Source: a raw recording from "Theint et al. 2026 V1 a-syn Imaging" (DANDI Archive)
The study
Lewy body dementias involve alpha-synuclein aggregates in cortical neurons and impaired visual perception. Thy1-jRGECO1a mice were injected in primary visual cortex (V1) with alpha-synuclein pre-formed fibrils, which seed aggregates, or a control solution, then imaged awake through a cranial window over the following months.

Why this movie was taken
It is one of many recordings made to compare spontaneous and visually evoked activity; it was not chosen for what it shows and may be uneventful. Mouse 408, awake and head-fixed, faces a black screen 2 months after injection; its treatment is not given. The plane is in upper-layer V1. jRGECO1a is a red calcium indicator that brightens in neurons and their processes when they fire; it does not report aggregates. Left: fluorescence, fixed contrast. Right: same field, rise above each pixel's 30th percentile in this clip, black 0% to white +82%; faint flickering grain is photon noise. The 59.6 s excerpt has 150 frames, about 0.4 s apart, each averaging four raw frames (10 Hz). Pixels are 1.1 µm. Frames are aligned and smoothed; depth motion remains and bleaching is uncorrected. Brief events are blurred.

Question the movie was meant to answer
What spontaneous activity occurs in this V1 field without a patterned visual stimulus, where and when?

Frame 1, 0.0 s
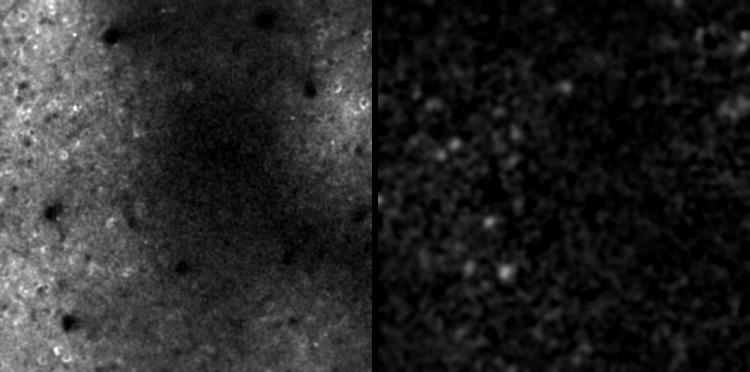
Excitatory pyramidal neurons in upper-layer V1 are the main cells reporting here, since Thy1 lines chiefly label projection neurons. Each spike opens voltage-gated calcium channels, calcium binds jRGECO1a, and fluorescence rises quickly, then decays over hundreds of milliseconds as calcium is pumped out, so a transient is a delayed, smoothed trace of firing. Some somata appear as rings because the indicator is largely kept out of the nucleus; the grainy haze between them is neuropil, the mesh of dendrites and axons. Round dark gaps are probably vessels cut in cross-section, and the broad dark centre is probably shadowed by a surface vessel, so apparent silence there is weak evidence of inactivity.

With no patterned stimulus, firing must come from recurrent cortical input, thalamic drive and brain state such as arousal or running. The recording probes this ongoing activity; in other work, alpha-synuclein seeding has disturbed synapses and excitability, but this mouse's treatment is not given.

At the start the network is sparsely active: a handful of separate, roughly soma-sized spots sit modestly above baseline, mostly in the better-lit tissue beside the shadow, the strongest in the close-up. The neuropil shows no general rise, arguing against a population-wide burst. One frame cannot tell whether these cells' calcium is rising or decaying.

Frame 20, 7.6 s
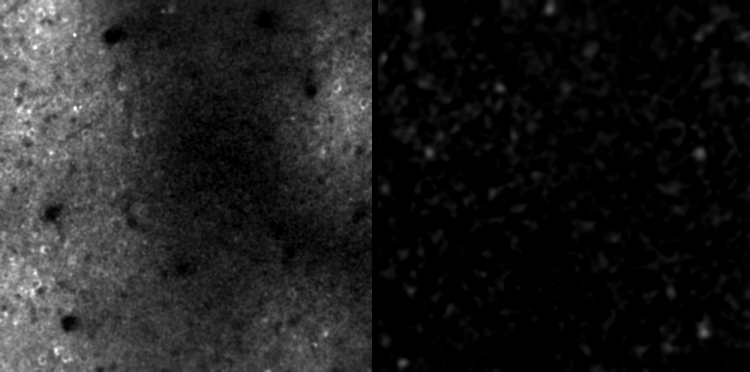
The network keeps firing sparsely, usually one to a few neurons at a time, with one brief shared rise. The cells raised at the start have mostly fallen back by 1.2 s, as expected if they had fired just beforehand. Two somata near the lower margin flash at 1.6 s. Two neighbours in the better-lit tissue rise at 2.4 s, then diverge: one is raised again from 4.0 s, peaks at 4.8 s and drops by 5.2 s, while the other strengthens only at 6.4 s and is gone by 7.6 s. Their separate bouts suggest individual synaptic drive.

At 4.8 s the first neighbour peaks together with a soma at the shadow's upper edge, and the neuropil lifts by about 6% across the field and about 12% in the lower well-lit tissue. The lift is gone by 5.2 s. Because it is patchy and soma outlines do not change with it, shared input to dendrites and axons is likelier than a depth shift. In other Thy1-jRGECO1a lines the signal halves in 0.11 to 0.18 s (PMC6181368), so calcium can rise and fall this quickly. The edge soma then bursts more strongly at 7.2 s with little neuropil rise, and the field is quiet by 7.6 s.

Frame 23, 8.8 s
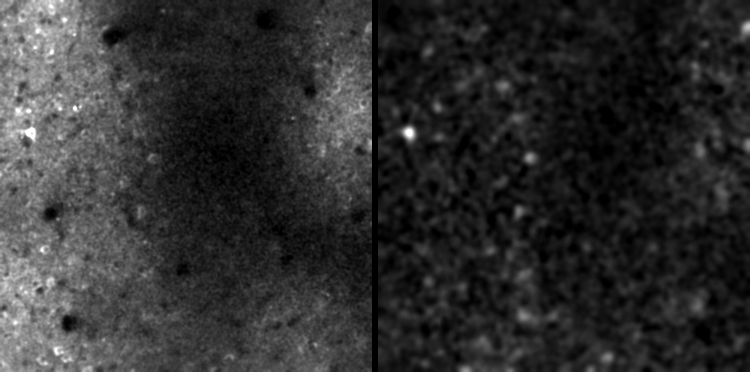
Activity shifts from isolated turns to a second broad rise, larger than the one at 4.8 s. At 8.0 s the field is still sparse, and at 8.4 s one soma in the well-lit tissue brightens modestly. By 8.8 s a close neighbour, the same soma that peaked at 4.8 s, has gone from baseline to a transient about as strong as the one at 7.2 s, within one frame, while the first has faded. So large and abrupt a rise probably reflects a short burst of spikes, with calcium entering faster than pumps can clear it.

At 8.8 s several somata along the shadow's near edge and at the far margin are also raised, and the neuropil lifts by about 7% across the field, up to 11% on the far side. Many dendrites and axons probably receive shared input, perhaps from an arousal or movement-related change in state. Soma rings and vessel outlines change no more than between other frames, so a depth shift is a weaker explanation, though a very small one cannot be excluded. The burst in the single soma is firmer evidence than population recruitment, which needs to persist in later frames.

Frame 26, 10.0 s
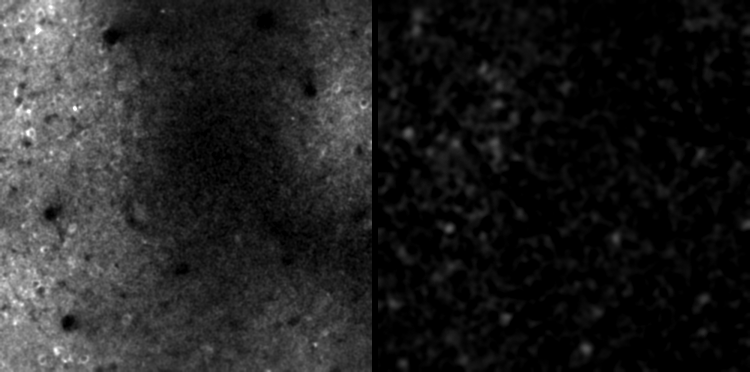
The strongly active neuron is ending its burst and clearing calcium. Its signal stays near peak from 8.8 to 9.2 s, so spiking probably continued past onset, then falls at 9.6 s and is only a faint remnant by 10.0 s. Because the indicator itself should halve in well under a frame, the fall over two frames suggests spiking tapered off rather than stopping at once.

Other cells take brief turns around it. A close neighbour is raised at 9.2 and 9.6 s and largely gone by 10.0 s, a soma near the outer margin appears at 9.6 s, and another soma farther along the well-lit tissue peaks at 9.2 s, drops at 9.6 s and weakly reappears at 10.0 s, probably from renewed firing.

The broader rise at 8.8 s did not become sustained recruitment: most shadow-edge spots faded quickly, and the neuropil signal declined in steps over about a second, reaching slightly below its usual level by 10.0 s. So gradual a decline, with soma and vessel outlines no more changed than usual, fits waning shared input better than a sudden depth shift.

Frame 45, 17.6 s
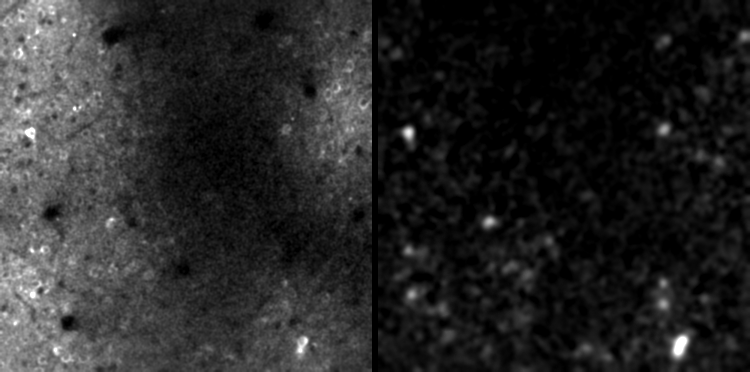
The network returns to turn-taking among a recurring set of neurons, punctuated by small groups firing together. At 10.8 to 11.6 s two touching somata in the well-lit tissue, one ringed and one filled, are raised together; by 12.4 s only the ringed one stays active. A far-side soma peaks at 12.8 s. At 14.8 s the ringed soma bursts strongly without its partner, together with the recurrently active well-lit soma and one at the shadow's edge, and all three are fading by 15.2 s. A soma high on the shadow's edge and one on the far side flash at 16.0 s, and at 16.4 s almost every soma is quiet.

A soma near the lower margin fires at 16.8 s. An elongated, two-lobed body farther along that margin is faintly raised from 16.4 s, with its ringed upper lobe leading at 17.2 s, and both lobes are intense at 17.6 s. The separate ring and the lead suggest two touching neurons rather than one soma and its dendrite. The recurrent well-lit soma and several others are also raised, including one beside the shadow's near edge, without a strong neuropil rise. Soma rings and vessel outlines are no more changed than usual, so shared drive to a small group is plausible and movement is not needed to explain it.

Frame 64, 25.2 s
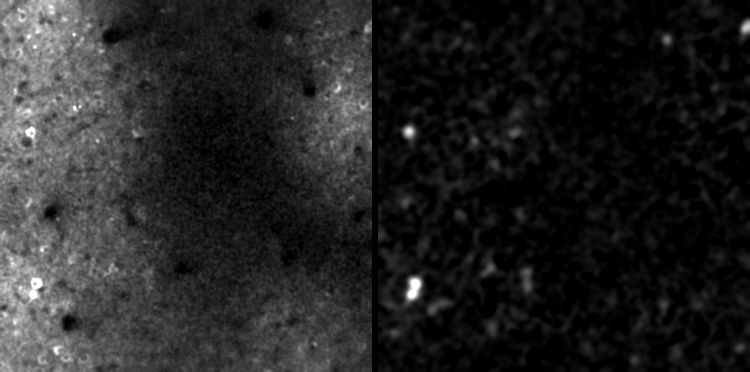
The network passes through two broad neuropil rises back to brief individual firing, ending with a strong paired burst. The two-lobed body near the lower margin resolves into two touching neurons: the lower one is bright alone at 18.4 s and the ringed upper one dominates at 18.8 s, so each fires in its own bouts. The neuropil lifts by about 7% at 18.4 to 18.8 s while well-lit somata are also strongly active, falls back by 19.6 s, lifts again by about 6% at 21.2 s and is quiet by 22.0 s. Soma outlines stay steady through both rises, so shared axonal and dendritic activity is likelier than a depth shift.

The recurrently active well-lit soma fires at 17.6 to 18.0, 21.2 to 22.0 and 25.2 s, suggesting separate bouts. Other cells take over at 22.8 s, but changing rings make some of these uncertain. In the pair of touching somata, the ringed one is raised at 24.0 s, the filled one leads at 24.8 s, and by 25.2 s both are intense while the neuropil stays quiet, with a thin process, probably a dendrite, faintly visible from the filled one. Common input or direct coupling could explain the local co-activation; their different leads argue against signal spill as the whole cause.

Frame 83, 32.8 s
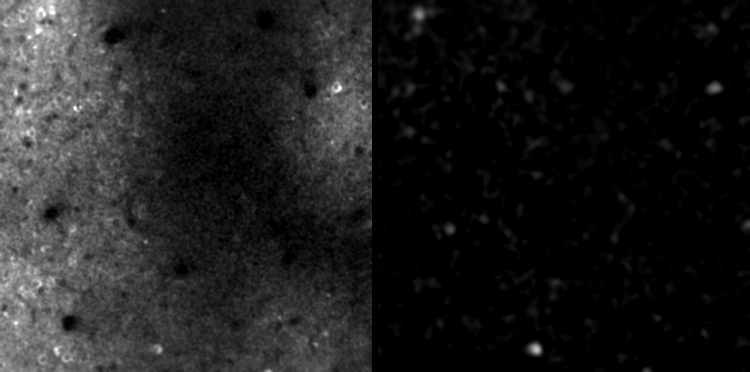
The paired burst ends unequally, and the network returns to asynchronous firing passed among different neurons. The filled partner drops at 25.6 s and is nearly gone by 26.0 s, while the ringed one stays near peak through 26.0 s and falls at 26.4 s, so it probably kept spiking for almost a second. This unequal ending argues against signal spill explaining both transients. The recurrently active soma is already low by 25.6 s, and a soma at the shadow's edge fires at 25.6 to 26.0 s.

A soma at the shadow's upper near edge then fires in separate bouts, at 26.4 to 27.6 s and most strongly at 29.6 to 30.4 s, with weak signal to 31.6 s. Other turns follow: the lower far-side ringed soma, one of the pair active at 18 s, fires at 30.4 s and again at 32.0 s; a soma near the upper margin is strong at 30.8 to 31.6 s; and a well-lit soma seen at 28.8 s bursts at 31.6 s.

At 31.6 s the neuropil lifts slightly. By 32.8 s it is about as low as in earlier troughs at 22.0 and 27.2 s, while a soma near the lower margin and a far-side ringed cell are active. Soma rings change more than usual between these last frames, so a small depth shift may contribute to this quiet.

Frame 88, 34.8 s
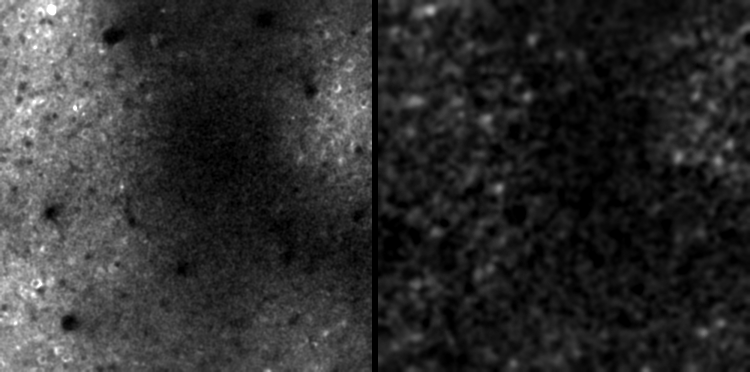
Individual neurons take strong, brief turns, then the neuropil lifts abruptly across the field. The far-side ringed cell, already raised at 32.8 s, bursts at 33.2 s and keeps only a weak remnant at 33.6 s. Its ring remains visible, so the fall is probably mainly spiking stopping and calcium clearing, though a depth shift could speed it. The soma near the upper margin of the well-lit tissue peaks at 33.6 s, dips at 34.0 s, strengthens at 34.4 s and is faint by 34.8 s, suggesting two bouts.

Between 34.4 and 34.8 s, the neuropil rises in both better-lit regions, most on the far side, with scattered small spots but no intense somatic burst. Shared input to dendrites and axons, perhaps with an arousal change, could produce this. However, fine structure also changes in the raw fluorescence, so tissue movement remains a strong alternative; one frame cannot show whether the rise lasts.

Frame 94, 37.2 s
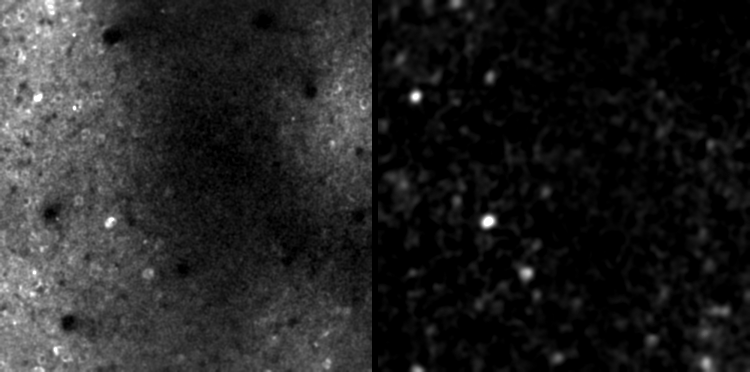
The network enters its busiest spell so far, and one neuron beside the shadow's near edge is probably spiking repeatedly for about two seconds. Its soma rises abruptly at 35.2 s, is strongest at 36.8 s, at more than double its resting signal, and only slightly weaker at 37.2 s. Because the indicator's signal halves in a few tenths of a second or less, continued calcium entry is the likeliest explanation. A weaker signal filled the same soma at 0.0 and 17.6 s, so this cell fires repeatedly. Sustained firing is not by itself a sign of pathology.

More neurons are active at once than before, several in most frames against about two or three previously. A soma in the well-lit tissue bursts at 35.6 s and fades by 36.4 s, one farther up appears at 36.0 s and is strongest at 37.2 s, and a lower far-side soma fires from 36.4 s. Arousal or movement could raise activity this way. However, soma rings are now consistently different from before 34.8 s, so the plane has probably moved in depth and brought some of these cells into view. The long-firing soma stays bright through this, so depth alone is an unlikely cause for it.

The neuropil rise seen at 34.8 s lasts through 35.2 s, fades by 35.6 s, returns weakly around 36.0 to 36.4 s, then falls to its usual level despite strong somatic firing.

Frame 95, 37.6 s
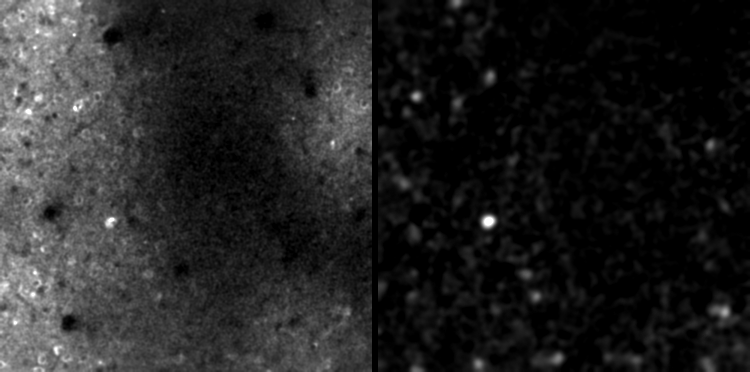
The neuron beside the shadow's near edge keeps its calcium high, extending its activation to about 2.4 seconds. Its signal is essentially unchanged from 37.2 s, so the slight weakening since 36.8 s was not the start of its recovery. In other Thy1-jRGECO1a lines the signal halves in 0.11 to 0.18 s (PMC6181368), so this plateau probably means spikes are still adding calcium about as fast as pumps remove it.

Its co-active neighbours do not share this persistence. The soma farther up the well-lit tissue has dropped from its peak to a moderate remnant, consistent with firing slowing or stopping. The ringed cell near the shadow has also dimmed. The tissue's fine structure barely changes between these two frames, so calcium clearance is enough to explain both falls, although the plane remains displaced from where it began.

The neuropil stays at its usual level, so the sustained firing still looks cell-specific, driven perhaps by persistent local input or the neuron's own excitability.

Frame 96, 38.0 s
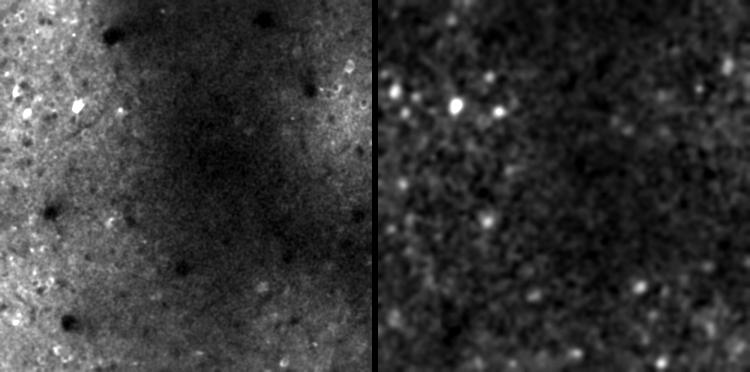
Activity passes abruptly from the long-firing neuron to a different group, and the neuropil rises with it more strongly than at any earlier moment. The neuron beside the shadow's near edge drops from its plateau to a moderate signal within one frame, so its spiking has probably slowed or stopped after about 2.4 s and pumping now outpaces calcium entry.

Meanwhile a soma in the upper well-lit tissue goes from a faint ring to an intense, filled body. Another soma toward the shadow and one near the outer margin also rise strongly. The neuropil lifts by about 12% over the whole field at once, shadow included, which suggests shared input reaching these cells and many surrounding processes, unlike the cell-specific firing just before.

However, ringed somata become visible on the far side and below the shadow as other fine structure changes, so a further depth shift could explain their apparent activation, part of the lift and some of the long-firing cell's drop. The intense soma, already in view before it brightened, is the firmest new burst.

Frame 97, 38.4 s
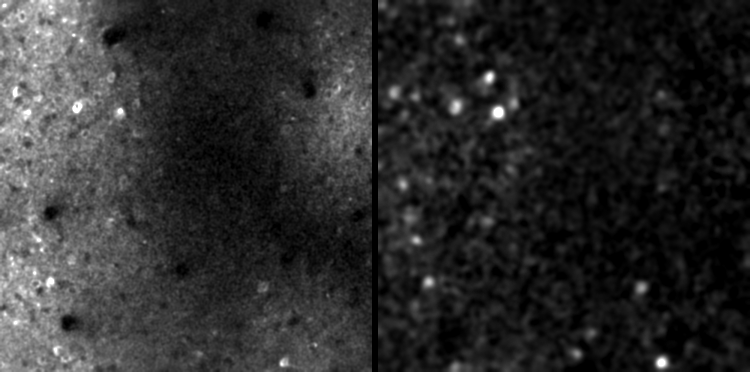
The shared rise at 38.0 s shrinks unevenly: the neuropil falls nearly to its usual level on the far side within one frame, but stays about 8% up in the well-lit tissue, where firing passes among individual cells. The intense soma in the upper well-lit tissue drops to a moderate signal and shows its dark nucleus again. Its ring remains in view, so the drop probably reflects a brief burst ending and calcium being cleared. The long-firing neuron beside the shadow is now only faint, supporting the end of its sustained bout.

The soma toward the shadow strengthens as its neighbour farther up rises sharply, so this local group is not peaking in step. Staggered input or different spike counts could explain that. A lower-margin soma also strengthens, and another appears in the lower well-lit tissue. Persistent neuropil signal around these cells suggests that local input continues there.

The ringed cell below the shadow remains visible, whereas an upper far-side ring disappears from the raw fluorescence. The plane is still displaced, so a depth shift may contribute to the far-side fall.

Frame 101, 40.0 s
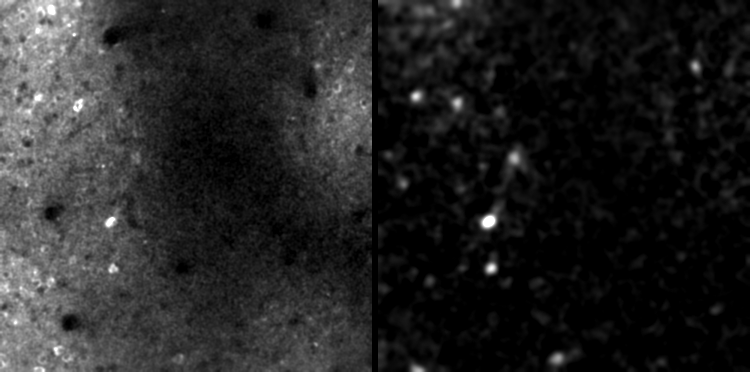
The neuron beside the shadow's near edge, which fired for 2.4 s and had gone faint by 38.4 s, starts a second strong bout while the group active at 38.4 s winds down. Its soma rises at 39.2 s and strengthens to the strongest signal in the field by 40.0 s, as bright as in its first bout, so calcium is probably accumulating over successive spikes. By then a thin, oblique streak leads from it toward a smaller spot nearer the shadow, suggesting calcium in its dendrite, perhaps from backpropagating spikes. The streak was hardly visible when this soma was equally bright at 36.8 s, so it could instead belong to another cell, or have entered the plane only now. A soma below it appears at 39.6 s and brightens.

Among the earlier group, the soma toward the shadow fades stepwise and is almost gone by 40.0 s. The previously intense upper soma strengthens again at 38.8 to 39.2 s before falling, suggesting a second bout. A far-side soma flashes at 39.2 s, when more cells are active together than in any earlier frame.

The neuropil stays about 5 to 6% up until 39.6 s and returns to its usual level at 40.0 s. Soma rings remain displaced throughout, so some newly visible cells may owe their appearance to depth.

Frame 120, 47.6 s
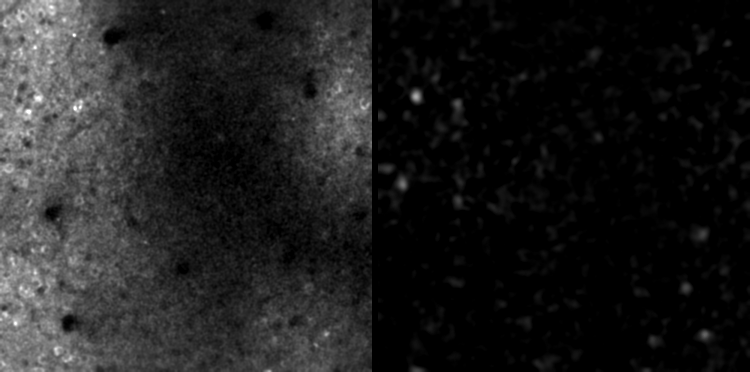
The busy spell ends, and after a quiet second the repeatedly active neuron beside the shadow fires a third bout with its neighbours. Signal falls across the whole field at 40.4 to 41.6 s, to 9% below its usual level, just as soma rings return toward their earlier arrangement, so a change of depth probably exaggerates this quiet while the bright soma of 40.0 s clears its calcium.

That soma rises again at 43.2 s and peaks at 43.6 s. At 44.0 s, as it halves, the spot at the end of the earlier streak becomes the strongest signal, round and soma-sized. These separate peaks make a second neuron likelier than the dendrite I suggested, though the streak could still be a process. A neighbour farther up and a lower well-lit soma are also raised, suggesting shared local input. At 44.8 s the neuropil lifts by about 7%, most over the upper shadow, where several small spots also brighten, so the shadowed tissue is not silent; changed far-side structure leaves movement as an alternative. Two lower well-lit somata and one near the lower margin fire at 45.6 s.

A well-lit soma strong at 42.4 s is absent at 46.4 s and active from 46.8 to 47.6 s, consistent with renewed firing. A crescent against the upper vessel lights up at 42.4 and 45.6 s without a clear shift of the vessel, so calcium in a neuronal soma or process along its wall is likelier than vessel movement.

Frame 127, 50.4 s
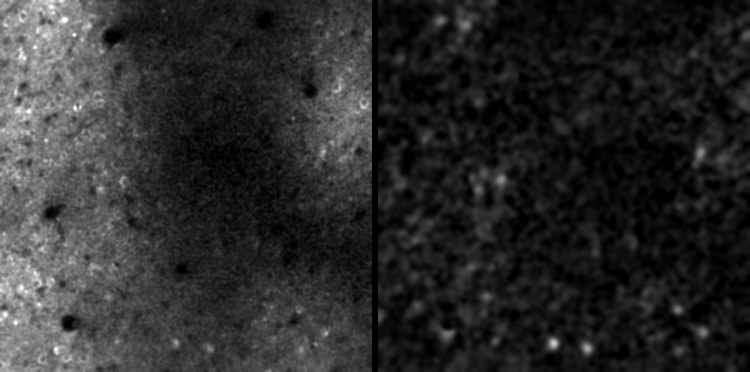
The network leaves its quiet spell with a weak neuropil rise, then passes firing between small groups of cells. A lower well-lit soma leads, rising at 48.0 s while the neuropil is still low. It strengthens at 48.4 s as the neuropil lifts, mainly on the well-lit side, fades at 48.8 s and is gone by 49.6 s, as expected for a short burst. Upper well-lit and far-side somata are raised at 48.4 and 48.8 s, suggesting shared input. A far-side ring brightens with them, but it was already in view at 48.0 s, so movement is not required.

At 49.2 s the crescent along the upper vessel gives the strongest signal in the field for a single frame, as it did more weakly at 42.4 and 45.6 s. Its repeated return to one place fits calcium transients in a cell or process against the vessel wall, although fine structure in the well-lit tissue also changes most at this frame.

At 49.6 to 50.0 s a soma near the shadow and two lower groups take over. By 50.4 s that soma has weakened beside a newly raised neighbour, and two lower-margin somata are strongest as the neuropil lifts by about 5%. One of them also flashed at 16.8 and 20.4 s in the same place, and structure is steady here, so real co-activation from shared drive is plausible.

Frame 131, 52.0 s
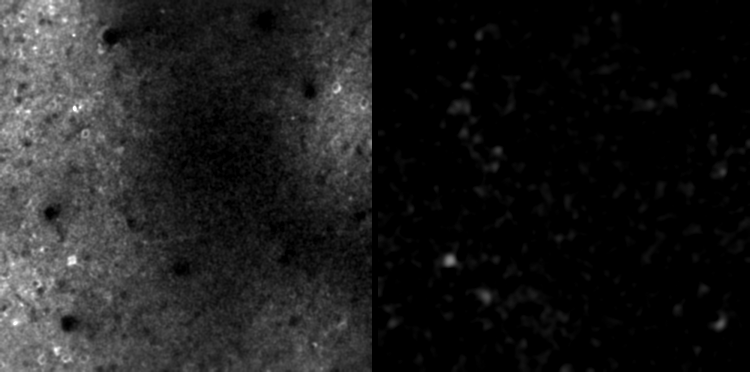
The network keeps passing brief activity between individual neurons, then its neuropil signal falls sharply. The two lower-margin somata of 50.4 s vanish by 50.8 s. With a half-decay of 0.11 to 0.18 s in other Thy1-jRGECO1a lines (PMC6181368), a short burst can clear within one 0.4 s frame, and soma outlines elsewhere do not change, so their loss does not require movement.

At 50.8 s the repeatedly active neuron beside the shadow is weakly raised again, with two adjacent far-side spots. The shadow cell is nearly gone at 51.2 s, while one far-side spot lingers weakly to 51.6 s. A lower well-lit soma climbs from faint at 50.8 s to a peak at 51.2 s and fades, consistent with a short burst. By 52.0 s another soma fills brightly, the firmest new burst.

A bright wedge beside the lower vessel at 50.8 to 51.2 s appears without a clear shift of the vessel, so activity in processes there is at least as plausible as movement. The fall of about 8% at 52.0 s is nearly uniform and includes the shadow. Shadowed neuropil carries the indicator too, so this reach does not separate waning shared activity from a brightness change; steady soma outlines make a depth shift the weakest explanation.

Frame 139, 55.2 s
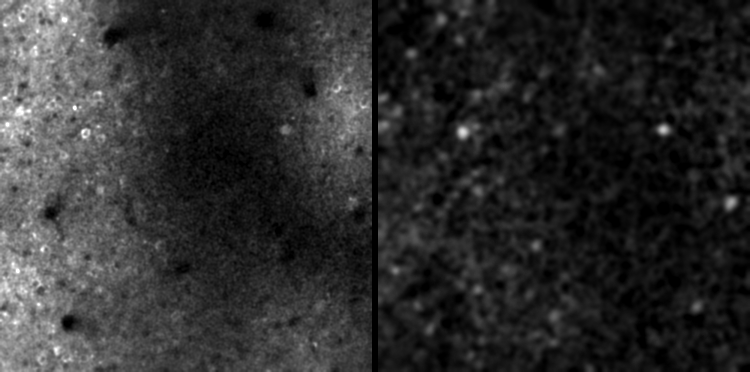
The network recovers from one of its quietest moments, and two widely separated neurons become strongly active. The soma that filled at 52.0 s fades by 52.4 s but remains faintly visible in the raw fluorescence, as expected from calcium clearance. Field-wide signal falls further, to about 8% below its usual level, while soma outlines stay steady, so reduced shared activity or a brightness change is likelier than a depth shift.

By 53.2 s a well-lit soma is active as nearby neuropil lifts, and it fades over the next frames. A soma at the shadow's far edge rises at 53.6 s, nearly disappears at 54.0 s and returns more strongly at 54.8 s. A bright point beside it stays constant meanwhile, so two bouts are likelier than the cell moving through the plane; it also fired at 17.6 s. It coincides at 54.8 s with an intense ringed soma across the shadow. That ring was in view at 52.0 s, so a burst is likely. Both weaken by 55.2 s.

Shared drive could link them, but the far-edge cell's earlier solo rise makes chance overlap plausible. The neuropil lift of about 6% at 55.2 s, strongest in the well-lit tissue and upper shadow, follows their strongest signals, so it did not trigger them.

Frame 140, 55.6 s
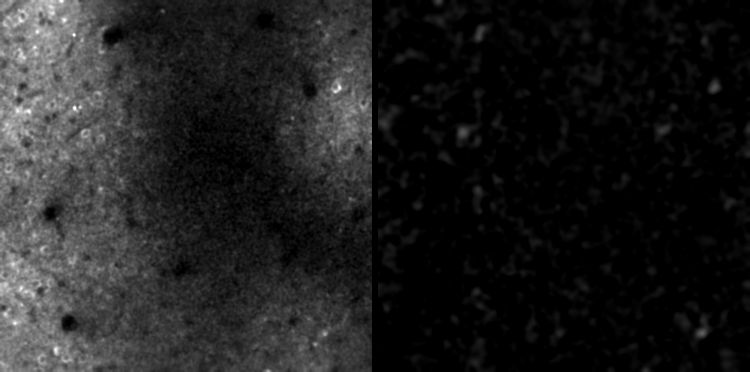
The two strong neurons keep clearing calcium, while the neuropil's lift collapses within one frame. The soma in the well-lit tissue stays visible as a ring in the raw fluorescence but keeps only a dim remnant, so its burst has probably ended. Its partner at the shadow's far edge also returns to the faint outline it had between its bouts, while a bright point beside it is unchanged, so its fall too is probably spiking stopping and calcium clearing rather than the cell leaving the plane.

Signal drops by about 10% across the field, from above to below its usual level, and the drop reaches the shadow. Shadowed neuropil also carries the indicator, and jRGECO1a decays fast enough for a shared input ending abruptly to look like this. Soma outlines change no more than usual, so a depth shift is not well supported, but a uniform brightness change cannot be excluded. The lift at 55.2 s gives little support for lasting recruitment. A far-side ringed soma, already in view at 55.2 s, brightens against this fall and is weakly raised, which suggests new firing.

